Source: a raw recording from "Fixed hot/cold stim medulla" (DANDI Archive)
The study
The collection was made to ask how medulla neurons represent hot and cold. Live larval zebrafish were imaged while the water flowing past them was warmed and cooled; optical planes were recorded one after another, each during its own run of about the same 18 min temperature sequence.

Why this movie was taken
It is one plane (index 14) of fish 89, 7 days post fertilisation, nac -/-; Elavl3-H2B:GCaMP6s, aimed at the medulla; neighbouring regions may be included. It was not chosen for what it shows. GCaMP6s is in neuronal nuclei: each small spot is a nucleus, brighter when its neuron is active. One grey panel, 0-1068 s, 171 frames, each a 6.3 s average of 15 raw frames, so faster changes are blurred; 0.893 µm per pixel. Approximate temperatures: about 24.6 °C to 27 s; 18.2 at 76 s; 25.4 at 103 s; 23.7 at 134 s; 30.7 at 159 s; 28.4 at 194 s; about 34 at 213-225 s; 32.0 at 316 s; 17.5 at 412 s, held to 496 s; about 25 at 539-625 s; 32-33 at 653-738 s; about 25 at 803-859 s; about 18 at 914-974 s; 30.2 at 1007 s; 24.8 at 1049 s; 31.6 at 1068 s. Lightly smoothed, fixed contrast, no motion or bleaching correction; speckle is photon noise, focus may drift, and orientation may be rotated or mirrored.

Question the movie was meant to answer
Does the fluorescence of nuclei in this plane change with water temperature, and if so where and when?

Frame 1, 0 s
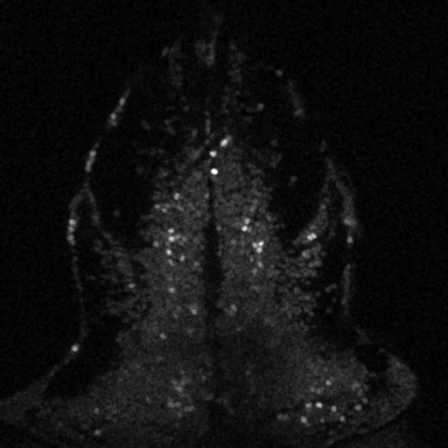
The medulla of a 7-day-old zebrafish links sensation to movement: its neurons receive input relayed from the head and body and help drive swimming through the spinal cord. Temperature is probably sensed first by trigeminal and other somatosensory neurons, and from other work in larvae, hindbrain circuits turn that input into signals for heating, cooling or absolute temperature that shape swimming. When a neuron fires, calcium enters and reaches the nucleus, where H2B-GCaMP6s brightens and fades over seconds, so this movie follows sustained activity rather than single spikes. The warm and cold steps will test which neurons follow the level of temperature, which respond to its change, and which ignore it.

At the roughly 24.6 °C baseline, most neurons are quiet: two dense halves of dim nuclei flank a dark midline, narrowing toward what is probably the spinal end. A sparse set is already bright, including roughly matching groups on both sides of mid-hindbrain, a few nuclei at the midline near the narrow end, and a scattered cluster at one side of the broad end, perhaps cerebellum or tectum. These neurons may be tonically active, but one frame cannot separate firing from high expression. The bright spots along the outer rim may be skin or peripheral cells.

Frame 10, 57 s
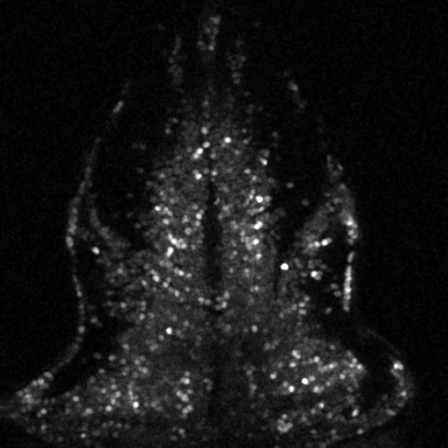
Cooling is recruiting many neurons across the hindbrain and its neighbours. At a steady 24.6 °C, from 13 to 25 s, activity stayed sparse; once the water began cooling after 27 s, more nuclei brightened, by 38 s at the broad end and in an oblique row in one half of the medulla. By 50 s the broad end had a dense active group, stronger on one side, and scattered cells lateral to the medulla were bright; some broad-end cells then eased while medullary cells on both sides kept rising. The staggered, cell-by-cell onset argues against a uniform optical effect of cold on GCaMP.

Probably cold-sensitive input reaches these circuits, perhaps with arousal or swimming added; level and rate of cooling cannot yet be separated. Cold may also slow calcium clearance, prolonging signals. Part of the rim brightened too, so its identity remains open. The altered pattern between 0 and 13 s preceded cooling and looks like a focus shift, so 13–25 s is the better baseline.

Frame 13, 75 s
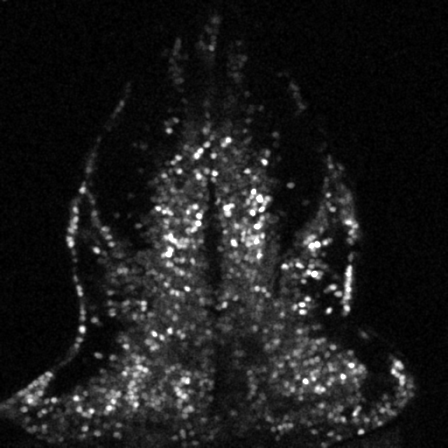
Cold drive to the medulla is still building as the water nears 18 °C. Neurons in both halves of mid-medulla brighten progressively through 63 and 69 s and are strongest at 75 s, with groups near the midline now joining the lateral ones. Roughly matching recruitment on both sides fits a bilateral cold-responsive population, although slow nuclear calcium would also let signals accumulate during steady firing.

The cells lateral to one side of the medulla have grown from a few active neurons into a cluster; they may belong to a cranial sensory ganglion, but the plane cannot confirm this. At the broad end, activity has become more balanced as the initially weaker side catches up.

Not every neuron follows this rise: much of the oblique row and one bright lateral cell fade while neighbours climb, suggesting transient responses to the onset or early phase of cooling. A slight focus shift around 69–75 s could explain some of these exchanges, but less readily the gradual mid-medullary increase.

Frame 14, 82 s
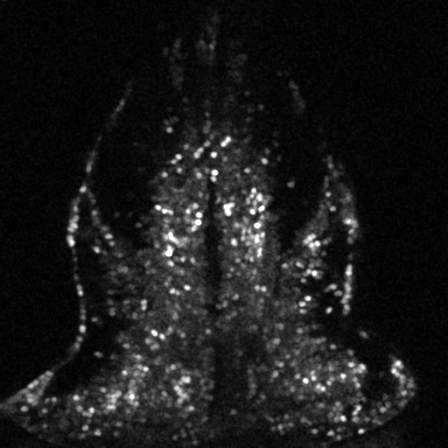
The cold drive is starting to ease, and different groups of neurons let go at different speeds. The water reached its minimum of about 18 °C at 76 s and has just begun to warm. In the lateral cluster, which had been recruited during cooling, many neurons are already dimmer, most clearly in the row nearest the medulla. A few neurons there remain bright. In mid-medulla, by contrast, the strongest groups in both halves and beside the midline largely hold their activity, although some of their neighbours fade.

If the lateral cells are sensory, as suggested earlier, their input may fall as soon as cooling stops, while medullary neurons outlast it through sustained firing or simply slow nuclear calcium clearance. One frame cannot separate loss of cold drive from adaptation. The adjacent rim also dims, so a small focus change may contribute on that side. No clear warming-activated population has appeared yet.

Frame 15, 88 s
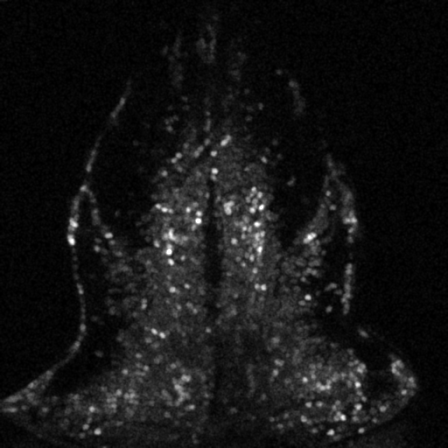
Much of the cold-evoked activity is now collapsing, although the water, at roughly 21 °C on its way up, is still colder than baseline. The fall has spread from the lateral cluster to both sides of the broad end and much of the medulla. It does not by itself favour cooling over cold as the drive: each of these regions has returned to about the brightness it had near 50 s, when the falling water passed the same temperature, so overall activity is following temperature level in both directions. Slow nuclear calcium clearance could hold signals up during warming and so hide some adaptation. Individual neurons do differ: about half of the active nuclei are brighter now than at the matched temperature during cooling, and about a third are dimmer.

Columns of neurons in both halves of mid-medulla and a few midline cells are among the more persistent, though several have weakened. These may carry a longer cold signal or simply have clearer, slower calcium decay; their behaviour near 25 °C will help decide. In the lateral cluster, only a small group at its spinal-side edge and an isolated cell still stand out. The rim also dims, so focus may contribute, but neighbouring nuclei fade unequally. No clear warming-activated group has emerged.

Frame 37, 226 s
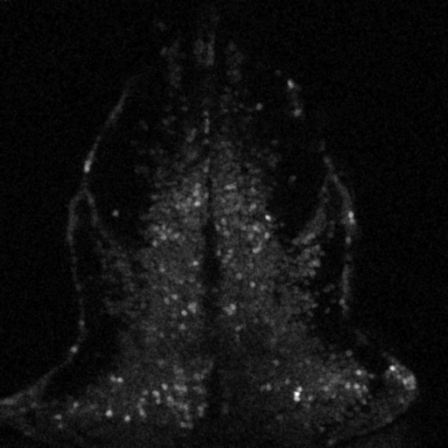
The cold-evoked state has shut down, and a different, sparser activity pattern appears near the hottest water. By 113 s, at about 25 °C, most of the persistent mid-medullary columns had faded, so their activity did not long outlast the cold; low-temperature coding and slow calcium decay both remain possible. A brief flare then peaked at 126 s: patches in both medullary halves, the spinal-side edge of the lateral cluster and both broad-end sides brightened, and most were quiet again by 151 s. The water had slipped to about 24 °C, but the plane also shifted as the flare built, so a movement-linked burst is as likely as a response to mild cooling.

One side of the broad end became active at 182–201 s, while the water cooled from about 31 to 28 °C, and faded by 207 s once warming resumed. That timing fits sensitivity to cooling from a warm state better than heat.

The plane then moved sharply between 207 and 214 s. By 220 s, near 34 °C, neurons were bright in patches of both medullary halves and in matched groups flanking the midline, and by 226 s across both broad-end sides. These are candidate heat-responsive neurons, but they appeared with the shift, which could have brought different cells into view.

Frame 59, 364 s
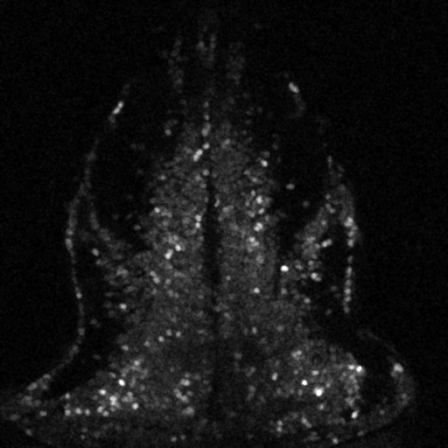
Renewed cooling is recruiting a broad population, and the hot-water activity from the previous note has mostly not lasted. By 251 s the matched pair beside the midline and much of the broad-end activity had faded. Other neurons flanking the midline farther toward the spinal end were bright, then weakened by 270 s. With the water probably still above 30 °C, this fits transient heat responses, although a focus change between 226 and 251 s weakens that reading. One side of the broad end stayed active.

Recruitment was modest by 320–339 s, then strong at 364 s across both medullary halves, both broad-end sides and the lateral cluster, whose return supports a repeatable cooling response. The tissue outline is fairly stable after 251 s, so focus alone is unlikely. Interpolation puts the water near 25 °C, where most neurons were initially quiet, favouring falling temperature over absolute cold as the drive. A small midline-adjacent group near the spinal end was already bright by 295 s, before the main cooling, so its drive may differ.

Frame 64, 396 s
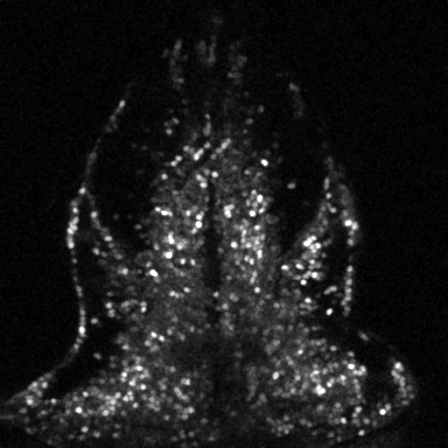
Cold drive is now engaging most of the responsive network, and recruitment quickens as the water falls from about 25 °C toward an interpolated 20 °C. Neurons in both mid-medullary halves brighten steadily from 364 s, then more join between 383 and 396 s. The lateral cluster fills in, and scattered cells lateral to the opposite half also light up, making the response more bilateral. Both broad-end sides become densely active, while oblique rows on either side of the midline near the spinal end join late, around 390–396 s.

This staggered order probably reflects different cold thresholds or slow integration of sustained input. Neurons also differ in time course: a bright cell at the medullary edge beside the lateral cluster fades as its neighbours rise, and a lateral pair in the opposite half peaks around 377–383 s. The outline is stable, so focus explains little, although the rim brightens too.

Because recruitment grows with deepening cold, the earlier preference for falling temperature over absolute cold was too strong; the coming hold near 17.5 °C should separate them.

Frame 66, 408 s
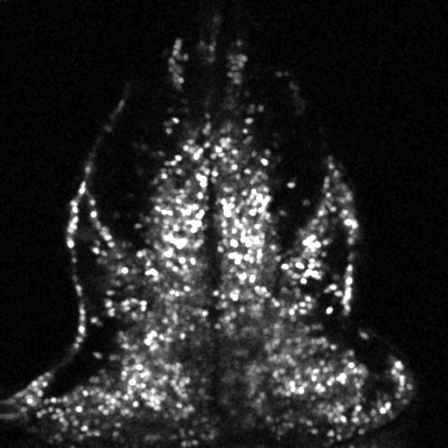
The medulla is in a much stronger, shared cold response. It was under way by 396 s, near an interpolated 20 °C, and mean brightness in both mid-medullary halves then rose by about 40% in each of the next two frames, at 402 and 408 s, as the water reached about 18 °C. Many previously dim neurons join and fill mid-medulla on both sides of the midline. If cooling is roughly steady, such acceleration exceeds what a proportional readout of temperature would give. It probably reflects many cells crossing a cold threshold, recurrent excitation, or a bout of swimming or struggling.

Paired columns near the spinal end, faint at 390 s, appear by 396 s, double by 402 s and strengthen again at 408 s, while the midline cells between them change little. They may be spinal-projecting or spinal neurons, which would fit motor recruitment, but behaviour is not recorded here. The lateral cluster was already bright and gains less, about 25–30% a frame, so it leads the medulla, as sensory input might. Broad-end gains are smaller still by 408 s and mixed; some cells at its far edge dim, hinting at slight focus drift that cannot explain the matched medullary rise.

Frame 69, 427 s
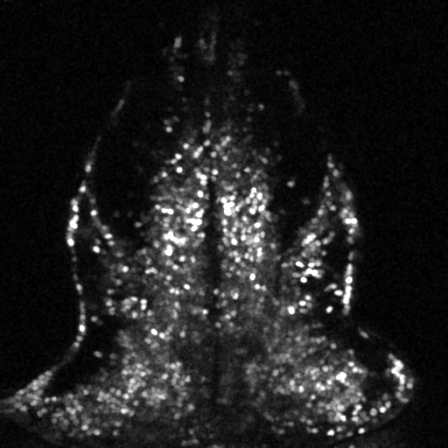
With cooling over, much of the response is relaxing even though the water stays near 17.5 °C from 412 s. Loss of cold cannot explain this, so many neurons are probably adapting or were driven by falling temperature, which partly restores the preference I softened at 396 s.

The paired columns near the spinal end fade first: they lose about a third of their brightness by 415 s, just as mid-medulla edges up to its peak, and most of their cells are faint by 427 s. Two or three cells in one column stay bright. The rapid loss in the rest fits a brief motor or arousal burst around 408 s, with slow nuclear calcium clearance shaping the tail, whereas the survivors have some longer drive. Mid-medulla declines after 415 s, and both broad-end sides dim more gradually.

Groups flanking the midline in both medullary halves, and several lateral-cluster cells, remain bright and are candidates for reporting cold level, although 15 s of hold is too short to exclude slow decay. In the lateral cluster, cells nearest the medulla fade while others hold and one at its broad-end side brightens. The stable outline and rim argue against focus as the main cause.

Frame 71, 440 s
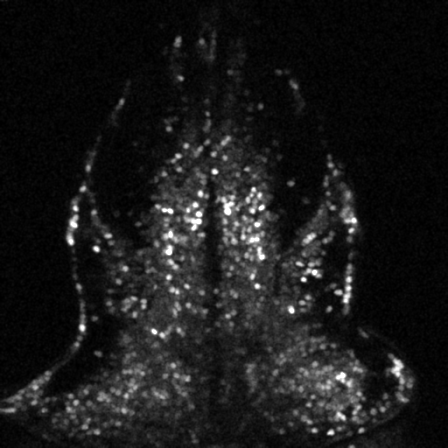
Adaptation continues with the water held near 17.5 °C, and the cold response is narrowing to a smaller, more persistent set of neurons. From 427 through 433 to 440 s, most mid-medullary neurons dim gradually in both halves, especially toward the broad end, while the compact groups flanking the midline and a more lateral column in each half stay bright. This is 28 s into the hold, probably several decay times of the nuclear signal even if cold slows clearance, so these survivors are likely still firing. That strengthens the case that they report cold level, though slow adaptation remains possible.

The lateral cluster also weakens, but unevenly: several central cells and one at its broad-end side persist while neighbours fade. If these cells are sensory, part of the medullary decline could be inherited from reduced input. Both broad-end sides dim, one keeping a brighter core. The stable outline argues against a large focus shift, although bleaching could contribute slightly.

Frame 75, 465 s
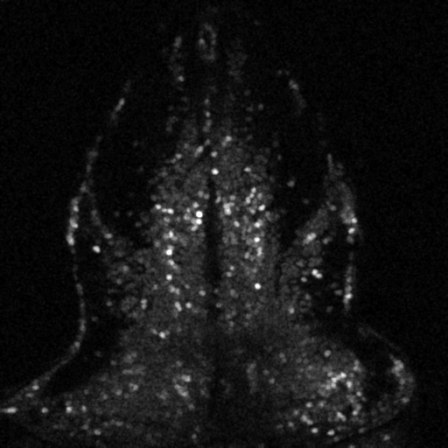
The cold response keeps adapting through 53 s of the hold near 17.5 °C, and the sustained code is becoming sparse. Most mid-medullary neurons fade smoothly from 440 to 465 s, but a column of separate cells in the half opposite the lateral cluster, a tight pair beside the midline on that same side, and a few cells in the matching lateral column stay bright. Such unequal decay among close neighbours argues against bleaching or simple calcium clearance and fits continued firing in the survivors, probably driven by cold level. The compact midline-flanking group in the other half dims substantially, so my 440 s case for level coding was too strong there.

In the lateral cluster, a central pair persists, while the cell at its broad-end side, which I listed as persistent, is faint by 465 s. Both broad-end sides dim further, one keeping its core. The rim and spinal-end nuclei also change slightly, so some focus drift is possible. Rewarming should test whether the survivors shut off.

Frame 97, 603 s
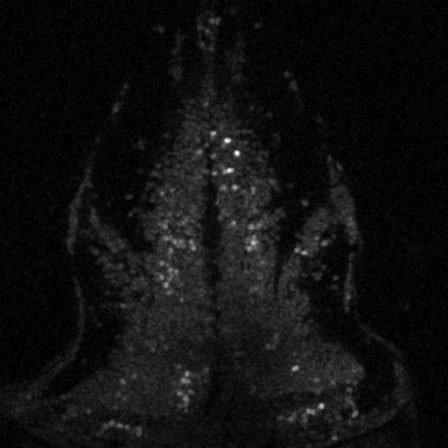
Rewarming switches off most of the cold-persistent neurons, which is the test they needed. At 490 s, 78 s into the hold, the separate columns in both medullary halves and the central pair in the lateral cluster were still bright, while one broad-end side had lost much of its core. By 509 s, at an interpolated 20 °C, the columns and pair had dimmed with the outline unchanged, which supports cold-level drive, although adaptation may contribute.

At 534 s, near 24 °C, a different set flared: midline-flanking patches, the spinal-side edge of the lateral cluster and spots in both broad-end sides. This may be a warming or movement-linked response, but the tissue looks smeared and a focus shift follows, so these may partly be different cells.

By 559 s activity was sparse, apart from a compact set of cells just to one side of the midline near the spinal end, which had emerged with the new plane from 546 s and began to dim by 603 s. At a steady 25 °C, patches in both mid-medullary halves strengthened modestly, by about a third in the half beside the lateral cluster, between 553 and 597 s. The plane was settling over the same period, so this could be resumed tonic firing or simply cells returning to focus.

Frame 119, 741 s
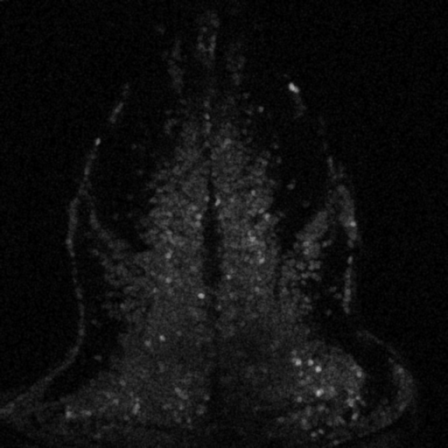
Warming coincides with loss of the activity that had built up at 25 °C, and a sustained hot phase recruits far fewer cells than cold did. The patches in both medullary halves and the midline-adjacent cells near the spinal end are still active at 628 s. The patches weaken from about 641 s, as the water passes 29 °C, but the midline-adjacent cells disappear mainly between 653 and 659 s, when the plane jumps. Tonic firing suppressed by warmth is therefore only one reading. Matched groups in both medullary halves also brighten again at 666–678 s, in 32–33 °C water, so heat does not silence that part of the medulla; they fade from about 690 s.

During the 32–33 °C hold, the clearest activity is in one side of the broad end, strong at 672 s but intermittent: the compact group bright at 697 s gives way to more scattered cells by 716 s, activity nearly lapses at 729–735 s, and other cells are bright at 741 s as cooling begins. With the outline then fairly stable, this looks like turnover in an intermittently active population rather than a steady heat signal. The opposite side and the lateral cluster brighten little. One rim cell near the spinal end brightens by 741 s; its identity remains unclear.

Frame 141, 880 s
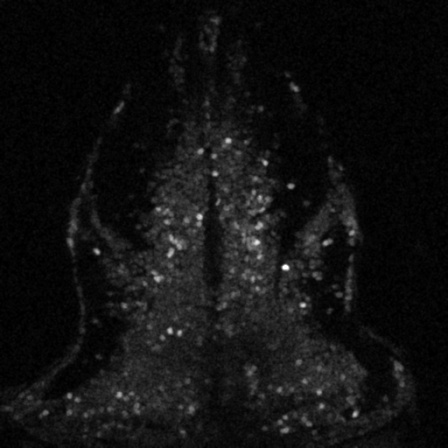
As the water leaves heat for 25 °C, activity returns first at the broad end and then in the medulla; renewed cooling below 25 °C recruits a much wider network. Both broad-end sides brighten from 741 s, peak near 779 s at about 28 °C and fade by about 835 s once 25 °C is held. That timing fits drive by cooling from a warm state rather than by heat itself. Patches in both mid-medullary halves and midline cells near the spinal end brighten from about 754 to 766 s and are clear by 810 s, weakening slightly later in the hold. Several of these midline cells are not the ones bright at 603 s, which lay farther to one side, so the two 25 °C patterns match only partly and release from heat is uncertain.

From 860 to 880 s, after cooling restarts, neurons join across both medullary halves, beside and within the lateral cluster, lateral to the opposite half, and in both broad-end sides, while the spinal-end midline cells weaken. The outline is stable, so focus explains little.

Cooling from 32 to 25 °C recruited few cells outside the broad end, but cooling from 25 °C toward an interpolated 22 °C, at a similar average rate, recruits many. Falling temperature alone is therefore insufficient for most of them: drive probably combines cooling with a cold threshold, although arousal or movement could contribute.

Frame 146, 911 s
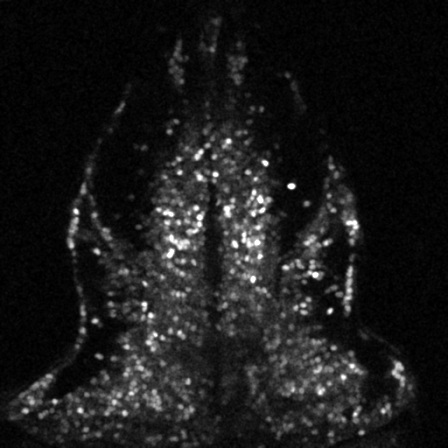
Deepening cold recruits the medulla with the same acceleration seen at 396–408 s. From 886 to 905 s, neurons in both mid-medullary halves brighten gradually and the lateral cluster fills in. By 911 s, near an interpolated 18.5 °C, brightness in both halves is up by more than a third in one frame, and many dim neurons join on both sides of the midline, together with the paired columns near the spinal end, which more than double; the midline cells between those columns change far less. The surge again comes in the last degree or two of cooling, which makes a chance movement less likely and favours a cold threshold, recurrent excitation or a cold-triggered motor or arousal burst.

Individual responses repeat too: the bright cell at the medullary edge beside the lateral cluster, strongest near 880–898 s, dims by 911 s as its neighbours rise, suggesting that it prefers early cooling.

Both broad-end sides also surge, by about 30%, much as they did in the corresponding phase of the previous cooling. The rim brightens as well, so focus or an optical effect may contribute, but the plane is stable and uneven gains among neighbouring nuclei argue against a purely optical effect.

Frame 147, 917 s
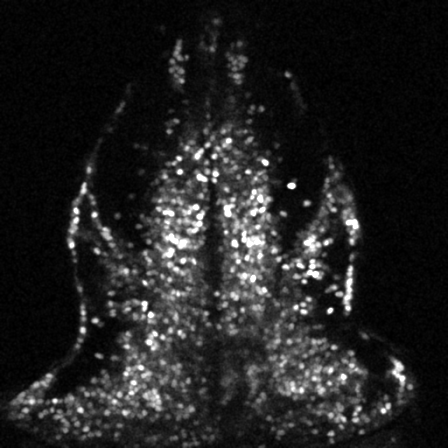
The cold-triggered surge reaches its height as cooling ends near 18 °C. From 911 to 917 s, the already active mid-medullary groups strengthen by another 40% or so, and many dim neurons join in both halves, extending recruitment toward the broad end. The lateral cluster fills in even more steeply, and cells lateral to the opposite half and both broad-end sides also rise, though individual cells gain unequally. Continued recruitment so close to the end of cooling probably reflects recurrent excitation or input still arriving, plus nuclear calcium that lags firing.

The paired columns near the spinal end brighten by a further two-thirds or more on both sides and reach the same level as at 408 s in the earlier episode. Their rise over two successive frames therefore repeats the earlier course rather than marking a longer bout, and again fits a brief, bilateral motor or arousal drive, although movement is not recorded.

The midline cells between the columns scarcely change, and the tissue holds nearly the same plane as at 911 s, so focus cannot account for gains this large and this selective.

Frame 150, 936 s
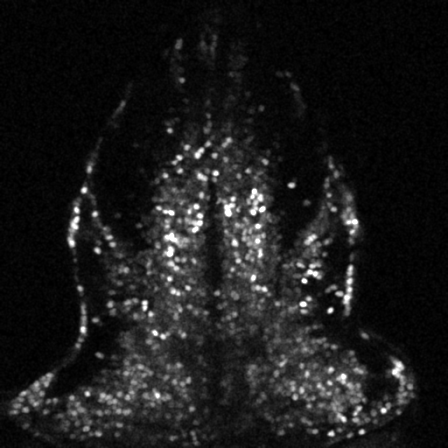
The medulla repeats its earlier adaptation: with the water held near 18 °C from 914 s, the broad surge subsides and a smaller set of neurons carries on. The paired columns near the spinal end fall most sharply, to half by 924 s, and most of their cells are faint by 936 s, although two or three in one column stay bright, as in the earlier hold; the midline cells between them stay visible. Many neurons recruited by 917 s dim alongside them, especially toward the broad end, which fits a brief shared burst, perhaps motor or arousal, followed by nuclear calcium clearance.

Compact midline-flanking groups and more lateral columns in both medullary halves remain bright 22 s into the hold, so they are probably still driven by cold, although slow decay could contribute. The lateral cluster thins unevenly, keeping several central cells and a few toward the broad end, and the isolated cell near its spinal side dims. Both broad-end sides fade more gradually. Such unequal decay argues against bleaching, while small changes at the rim and far broad-end edge suggest slight focus drift.

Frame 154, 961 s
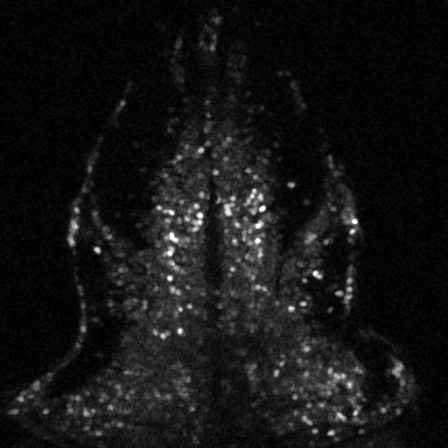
The cold response narrows again to a sparse, persistent code while the water stays near 18 °C. Most mid-medullary neurons fade gradually from 936 to 961 s, most completely toward the broad end. The separate column in the half opposite the lateral cluster, cells beside the midline on that side and part of the matching lateral column stay bright 47 s into the hold. The lateral cluster thins to a central pair, much as it did in the earlier hold, so persistence appears to be a repeatable property of certain positions, probably neurons with sustained cold drive rather than slow calcium clearance.

A few neurons run against the decline: one near the medulla–broad-end border brightens by 949 s, followed by single cells beside the lateral cluster and lateral to the opposite half at 955–961 s. They may be late cold-responsive, disinhibited or spontaneously active. Both broad-end sides dim, but the side nearer the lateral cluster keeps more active cells. Slight changes at the rim and spinal end suggest focus drift, which could account for some single-cell gains.

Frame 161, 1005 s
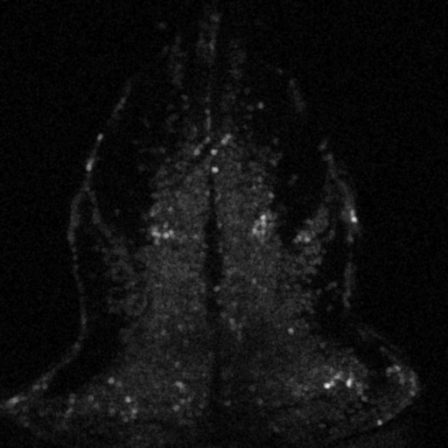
Rewarming again shuts off the cold-persistent neurons, and a brief flare of other cells follows. The columns in both medullary halves and the central pair in the lateral cluster stay active through 974 s, the end of the hold. By 980 s, near an interpolated 20 °C, the pair has faded sharply and most column cells have weakened with the outline unchanged, which supports drive by cold level, now in two episodes.

At 993 s, near 25 °C, matched patches flanking the midline and the spinal-side edge of the lateral cluster brighten, repeating the 534 s flare. That makes a response to warming out of cold more likely. However, the lateral cluster's edge also flared at 126 s, when the water was cooling slightly, and each flare came with or just before a plane shift, so a movement-linked burst remains as plausible. The midline-flanking patches weaken at 999 s and are gone by 1005 s, near 30 °C. Lateral groups in both halves and midline cells near the spinal end remain; the lateral groups sit where groups were bright at 220 and 672 s in hot water, so they are not simply silenced by heat. One broad-end side stays active. The plane jumps between 993 and 999 s, so focus contributes to these exchanges.

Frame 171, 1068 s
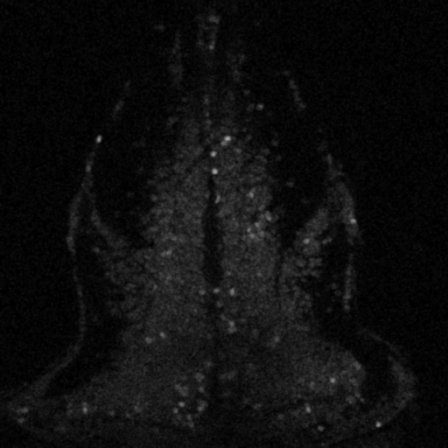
The medulla and broad end regain some activity as the water cools from 30 to 25 °C, then lose much of it on rewarming, but a shifting plane makes this the least certain episode. The lateral medullary groups still active at 1005 s fade by 1018 s, when the tissue outline has also changed. From 1030 to 1049 s, with the plane fairly steady, patches and columns brighten in both halves, and they weaken from 1055 s. That gain is probably real and fits release from heat, though mild cooling could also drive it. The compact off-midline set near the spinal end, seen at 553–603 s, reappears from 1024 s as the plane returns close to its position then, so its return may owe more to focus than to temperature.

Both broad-end sides dim by 1024 s, brighten again at 1030–1049 s as the water cools, and do not rebound in hot water at 1068 s. This repeats their rise on cooling from heat at 741–785 s and argues against a heat-linked reading.

By 1068 s, near 31.6 °C, the medullary groups are weak, and small groups beside the midline toward the broad end have appeared. The plane has moved again and even quiet tissue is dimmer, so heat suppression and loss of focus cannot be separated. Repeated cold recruitment remains the best-supported temperature response here.

